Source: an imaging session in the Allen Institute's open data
# Motor cortex cells active during drinking distinguish spout positions less than a millimetre apart

A mouse earned 19 rewards of water in this session. Each time it licked at nearly the same rhythm, and the valve opened for the same time. Yet the upper layers of its motor cortex responded in two quite different ways. On nine rewards, a group of seven neurons became strongly active. On the other ten, that group gave a third of the response and other neurons gained ground.

The two patterns followed a quirk of the task. The moving water spout sometimes overshot, and stopped 0.7 to 0.8 mm closer to the mouth. Twenty neurons were enough to tell which had happened on every rewarded trial.

The session was meant to train a single neuron, and that training failed. But a spout that crept forward, stalled and overshot gave an unplanned view of how this patch of cortex divides up the act of getting a drink.

## The circuit and the task

The cells are excitatory neurons about 125 micrometres deep in primary motor cortex, in upper layer 2/3, of a ten-month-old male mouse. They carry the calcium indicator GCaMP6s, which turns bursts of spikes into slowly fading flashes, imaged here about 19 times a second. The experimenter outlined 22 cells. Two outlines overlapped and count as one, leaving 21. Activity is given as percent change from resting fluorescence, so 100% means a doubling.

One cell, the conditioned neuron, controlled the spout. After a sound cue, fluorescence above a threshold drove the spout toward the head-fixed mouse in steps of 0.685 mm. Nine steps within ten seconds brought it into the reward zone, where a lick released water. The spout could keep stepping until that lick, so a strong signal or a late lick carried it a little further. It then stayed wherever it had stopped until the next trial began. There were 78 trials in 19 minutes.

In other work with this task, mice typically improve within tens of trials, and the conditioned neuron raises its activity more than its neighbours do (Daie and colleagues, 2026, bioRxiv preprint).

This session had an extra feature. After every completed trial, rewarded or not, the rig ran a blue-light stimulation period of about 2.4 seconds, during which the cells could not be seen. It began just over two seconds after a reward, so only the start and the aftermath of each drink were visible. The records do not say whether the brain contained a light-sensitive protein. With no light-free trials for comparison, its effect is unknown.

## 1. The conditioned neuron did not learn, and noise made most of the steps

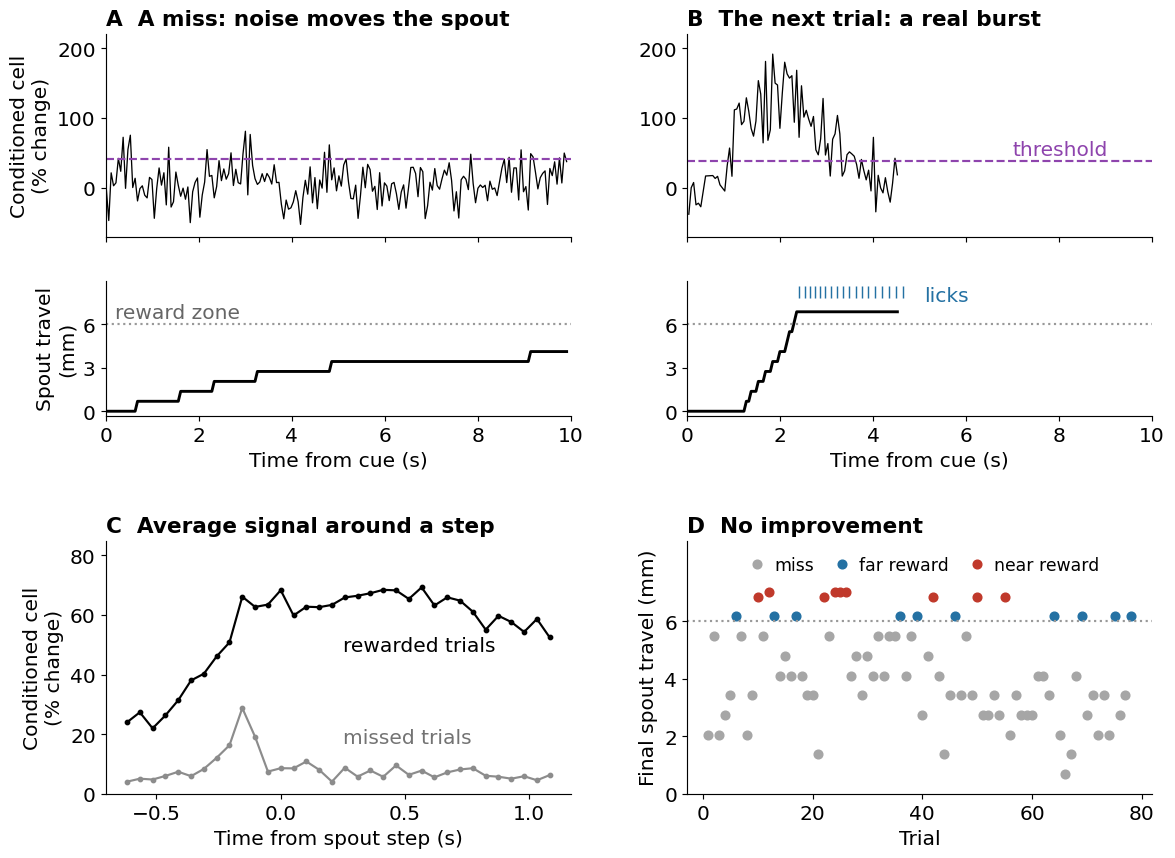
The mouse succeeded on 9 of the first 26 trials, 5 of the next 26 and 5 of the last 26. The conditioned neuron produced bursts that doubled its fluorescence about 1.1 times a minute during the task. The rate was similar in a short recording made beforehand, which held only five bursts. Eight of its 15 task bursts fell in the first half of the trials and seven in the second. Its mean activity per trial showed no trend (rank correlation −0.09).

Its bursts did matter when they came. The cell doubled its fluorescence around the moment of success on 11 of 19 rewarded trials, nine times before the deciding step, and during only 1 of 59 misses. The spout followed its signal with a delay of about 0.15 seconds throughout the session.

Most steps, however, had no detectable burst behind them. The threshold lay only about 1.6 standard deviations of measurement noise above the cell's usual level. Of 472 steps that could be checked, 79% were followed by no lasting rise in calcium, and on missed trials the share was 95%. The signal flickered upward for a frame or two and fell straight back, much faster than this indicator can fade (panel C). The spout therefore advanced on every trial. As the cell's resting glow dimmed by 13%, the average trial shrank from 6.7 steps in the first third of the session to 5.1 in the last, even though the experimenter lowered the threshold slightly.

A plausible reason for the failure is that feedback said little about the neuron. Real bursts came about once a minute among many meaningless movements. The blue light, or poor access to this particular cell, could also be responsible.

## 2. Groups of cells take turns around the reward

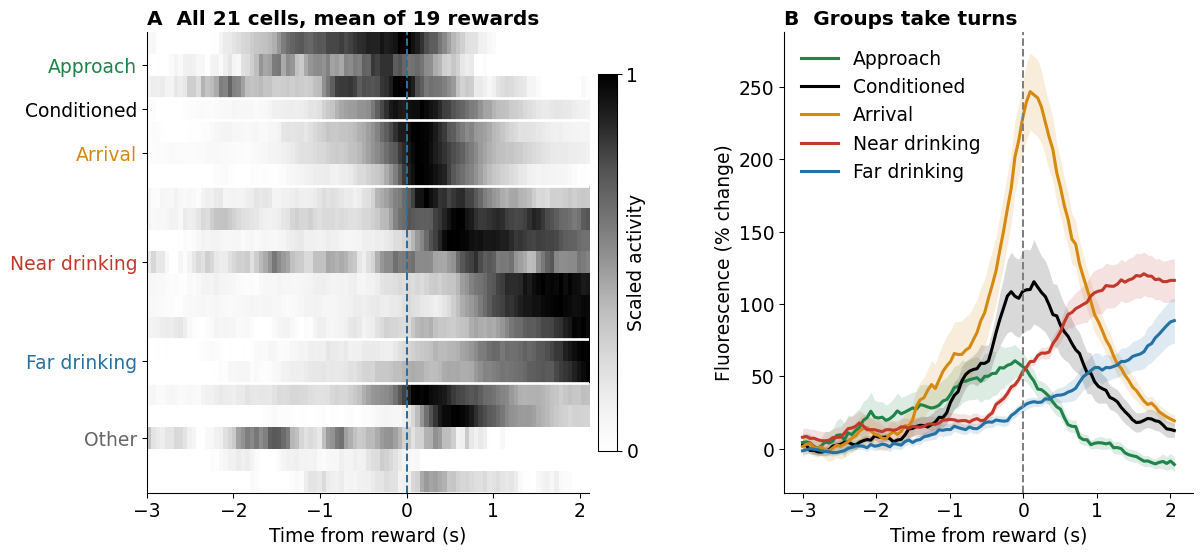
The cue itself did little. On 46 trials that followed a clear miss, none of the 21 cells responded reliably to it. The large responses gathered around the arrival of the spout, and on average they formed a sequence. The group names below describe timing in this session and are not cell types.

Three approach cells rose first, reaching half their average peak a second or more before the reward. They averaged 52% just before it and fell to rest (−3%) during drinking. They were sporadic, however. Each doubled its fluorescence on only six to nine of the 19 approaches, and four trials supplied half of the group's signal. The conditioned neuron reached half its peak about 0.6 seconds before the reward, as the task requires.

Three arrival cells followed, with a sharp peak of about 250% just 0.1 seconds after the reward. They then faded while the mouse was still licking at full speed. Nine drinking cells carried the next phase, and the slowest were still climbing two seconds later. This handover was dependable, with the arrival cells peaking before the drinking cells on 18 of 19 rewards. Five cells fitted none of these groups.

The conditioned neuron was not the strongest cell before success. It averaged 74% in the last 0.8 seconds, against about 30% for the median cell, but two arrival cells exceeded 140%. Almost every cell brightened somewhat at this time, and those small common rises may be light from surrounding axons and dendrites.

A single arousal signal would lift the cells together, so it cannot easily explain one group falling as another climbs. One guess is that each group receives input tied to a different part of the act: sensing the spout, reaching for it and taking in the water.

## 3. Arrival cells start before contact and need no water

The arrival cells usually began before the tongue touched the spout. Their mean signal passed 75% ahead of the first contact on 14 of 19 rewarded trials. The median lead was 0.15 seconds, although it reached half a second or more on five trials. The typical lead is about one lick cycle, so they may accompany the first tongue movement rather than plan it.

They also responded when the spout was almost within reach. With the spout at seven or eight steps and no contact yet made, two of them were 54% and 59% more active than with a distant spout at the same time in the trial. One approach cell gained about as much, and the median cell gained 13%. Both arrival effects survived a comparison with shuffled trials, whereas at five or six steps no arrival cell gained more than 18%. Leaving out the last half second before contact cut the two gains to 38% and 24%, so proximity alone is not a proven trigger.

Nine trials ended one step short of success, leaving the spout dry but just touchable. The mouse touched it on eight of these, compared with 2 of the other 50 misses. About five seconds later, just before the next cue, the arrival cells stood at 112%. At the same point after a reward they were at rest (−3%; p = 0.007).

These nine trials fell into two sets. On the six where the mouse touched the spout six or more times, the cells reached 140 to 196%, although the last recorded touch came 1.4 to 3.9 seconds before the cue. On the three with four touches or fewer, they stayed at rest. The spout was in the same place on all nine.

The arrival cells therefore need no water, and a nearby spout does not guarantee their activity. My best guess is that they fire during long, searching tongue movements, and stop once licking settles onto its target. Licks that missed the spout went unrecorded, so this could not be checked directly. Whisker touch could also contribute, since in the published task a pole on the spout signals its approach to the whiskers.

## 4. One extra step goes with a different drinking pattern

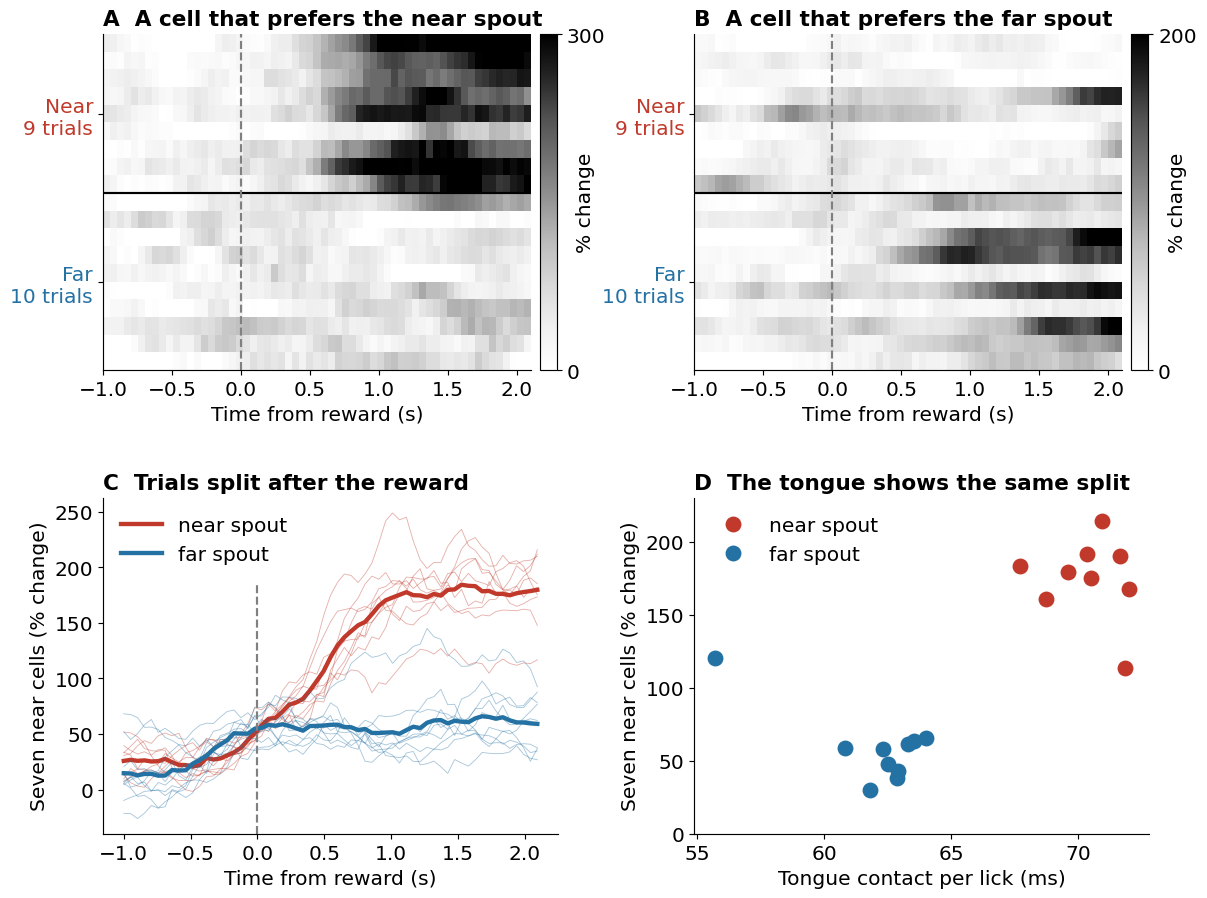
On ten rewarded trials the spout stopped after nine steps, which I call far. On nine it moved on by 0.7 to 0.8 mm, judging from its logged steps, which I call near. The two kinds were interleaved through most of the session, although the last four rewards were all far.

Between 0.8 and 2.1 seconds after the reward, 11 of the 21 cells distinguished the two positions, after allowing for the number of cells tested. Seven preferred the near spout. Together these near cells averaged 175% on near trials and 59% on far trials. The strongest gave 479% against 177%, and for two cells the weakest near response exceeded the strongest far response.

Four cells leaned the other way. Two were slowly rising drinking cells, which averaged 93% with the far spout and 36% with the near one. The other two were early responders, including one arrival cell, whose signals remained higher on far trials. The arrival group already peaked higher with the far spout, at about 275% against 165%, as expected if it follows longer reaches.

The pattern across all 20 unconditioned cells identified the position on 19 of 19 trials, each judged from the other 18. None of 2,000 shuffles did as well. In the second before the reward, the same cells scored 10 of 19, which is chance. They scored 15 in the first half second after it, and 19 from one second onward. The difference thus developed from the first licks onward, with no sign of a state that was already in place.

The tongue registered the change too. The mouse made a median of 18 licks in the first 2.2 seconds at either position, at 7.6 per second when near and 7.8 when far. But each contact lasted about 70 milliseconds at the near spout and 63 at the far one, and the trial medians did not overlap (panel D). Near bouts also tended to run longer, 3.4 against 2.6 seconds.

Duller explanations do poorly. Near trials tended to come earlier and to have larger bursts in the conditioned neuron. Removing the effects of trial order, burst size and time to reward still left 16 of 19 trials correctly identified (p = 0.004). The brain, tracked about once a second, shifted sideways by about one micrometre during drinking, slightly more on near trials. All seven near cells kept their preference when that motion was also taken into account, and shifts in depth were alike at the two positions. A shared background glow cannot by itself produce opposite preferences.

The split was not absolute. The first far reward drove the near cells as strongly as the weakest near reward did, despite having the shortest tongue contacts of all. The far drinking cells responded strongly on only about half of the far trials. I also noticed the split in the data rather than predicting it, so it needs repeating with spout position set deliberately.

Other work shows that neurons in mouse tongue and jaw motor cortex encode lick direction (Mayrhofer and colleagues, 2019, Neuron). In monkeys, motor cortex carries detailed information about tongue shape (Laurence-Chasen and colleagues, 2023, Nature Communications). The explanation here may be similar. A closer spout would change the posture of the tongue and jaw, or the touch they receive, and these cells could follow that change while the licking rhythm stays the same.

Another possibility is that water enters the mouth faster from the near spout. The strongest near cell fits this idea, since it reached half its peak at 0.65 seconds on near trials and 1.2 seconds on far ones. This session cannot separate movement, touch and swallowing.

## 5. The near cells outlast the lick bout and fade as the next trial begins

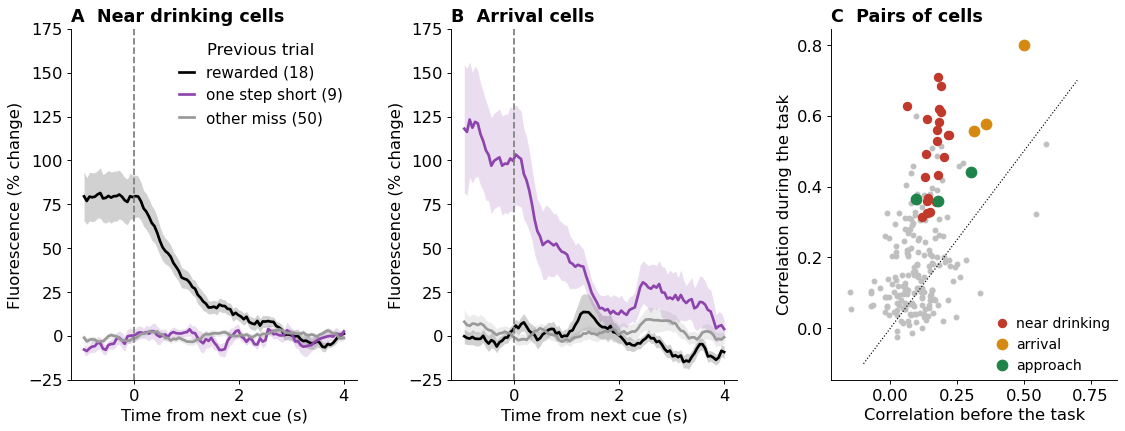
Steady licking ended about three seconds after a reward. Yet six to eight seconds after it, just before the next cue, the seven near cells still averaged 79% (panel A). After misses they were at rest. The two far drinking cells did not persist, averaging only 7% at this point after a reward.

One near cell was about three times as active in this late period as during early drinking, 101% against 31%. Another, which had preferred the near spout fourfold, was now equally active at both positions, at about 125%. Its early preference may therefore reflect how the drink unfolds rather than position itself.

Slow fading of the indicator is an unlikely explanation, because the group's signal held level for the visible second before the new trial and then dropped promptly. It was 56% in the first second of the new trial, 20% in the next, and indistinguishable from other trials in the third. The spout withdrew and the cue sounded within 0.2 seconds of each other, so either could have ended the activity. The blue light alone cannot explain it, since the light also followed misses. Nor did a dry spout one step short activate these cells (−5%), although that same situation drove the arrival cells (panel B).

Between trials, then, these cells showed three patterns. Near cells were active after a reward, arrival cells after most one-step misses, and neither group after a typical miss.

This resembles a memory of the last outcome, but continued mouth movement is the simpler reading. The mouse still gave occasional licks, a median of 2.5 in two seconds, and the cells were more active when it gave more (rank correlation 0.58). Rewards also brought no visible benefit to the next attempt. The mouse succeeded on 3 of 18 trials after a reward and 16 of 59 after a miss.

## 6. The near cells are barely active before the task

In 4.7 minutes recorded before conditioning, the average pair of cells was weakly correlated, at 0.11, compared with 0.22 during the task. Some structure carried over. Across all 210 pairs, the earlier correlations predicted the later ones (r = 0.45, p < 0.001 against shuffled cell identities; panel C above). The most tightly linked pair beforehand, which included an approach cell, went from 0.58 to 0.52, but a second pair that began almost as tight fell to 0.33.

The near cells behaved differently. Their mutual correlation was 0.50 across the task, but only 0.16 beforehand and 0.15 in quiet stretches of the task with the spout far away. Before the task their joint signal never exceeded 33% over a comparable window, against 175% during near drinking. Their correlation returned to its old level in quiet periods, so there is no sign that the session bound them together, although nearly silent cells would reveal little. They probably share an input that is present during and just after drinking.

The arrival cells offered one suggestive exception. Once before the task, all three peaked within about an imaging frame of each other, at about 180 to 340%, as large as their task responses. That event accounts for most of their earlier correlation, which falls from 0.39 to 0.13 without it. The trio could evidently act together before this day's conditioning, perhaps during an unrecorded tongue movement.

## What this says about the circuit

In this mouse, neighbouring excitatory cells separated the moments around the first contact with a spout from the drinking that followed, and a few responded less reliably during its approach. Their drinking responses tracked a change in spout position too small to alter the lick count. Activity that looks like a variable response to reward can therefore be a consistent response to slightly different physical circumstances.

These are 21 hand-picked cells and 19 rewards from one animal, so the fractions do not describe motor cortex as a whole. No face video was available, and nothing here shows that these cells cause the movements. The clearest prediction is that placing the spout at the two positions by hand, with no conditioned neuron involved, would call up the same two patterns.

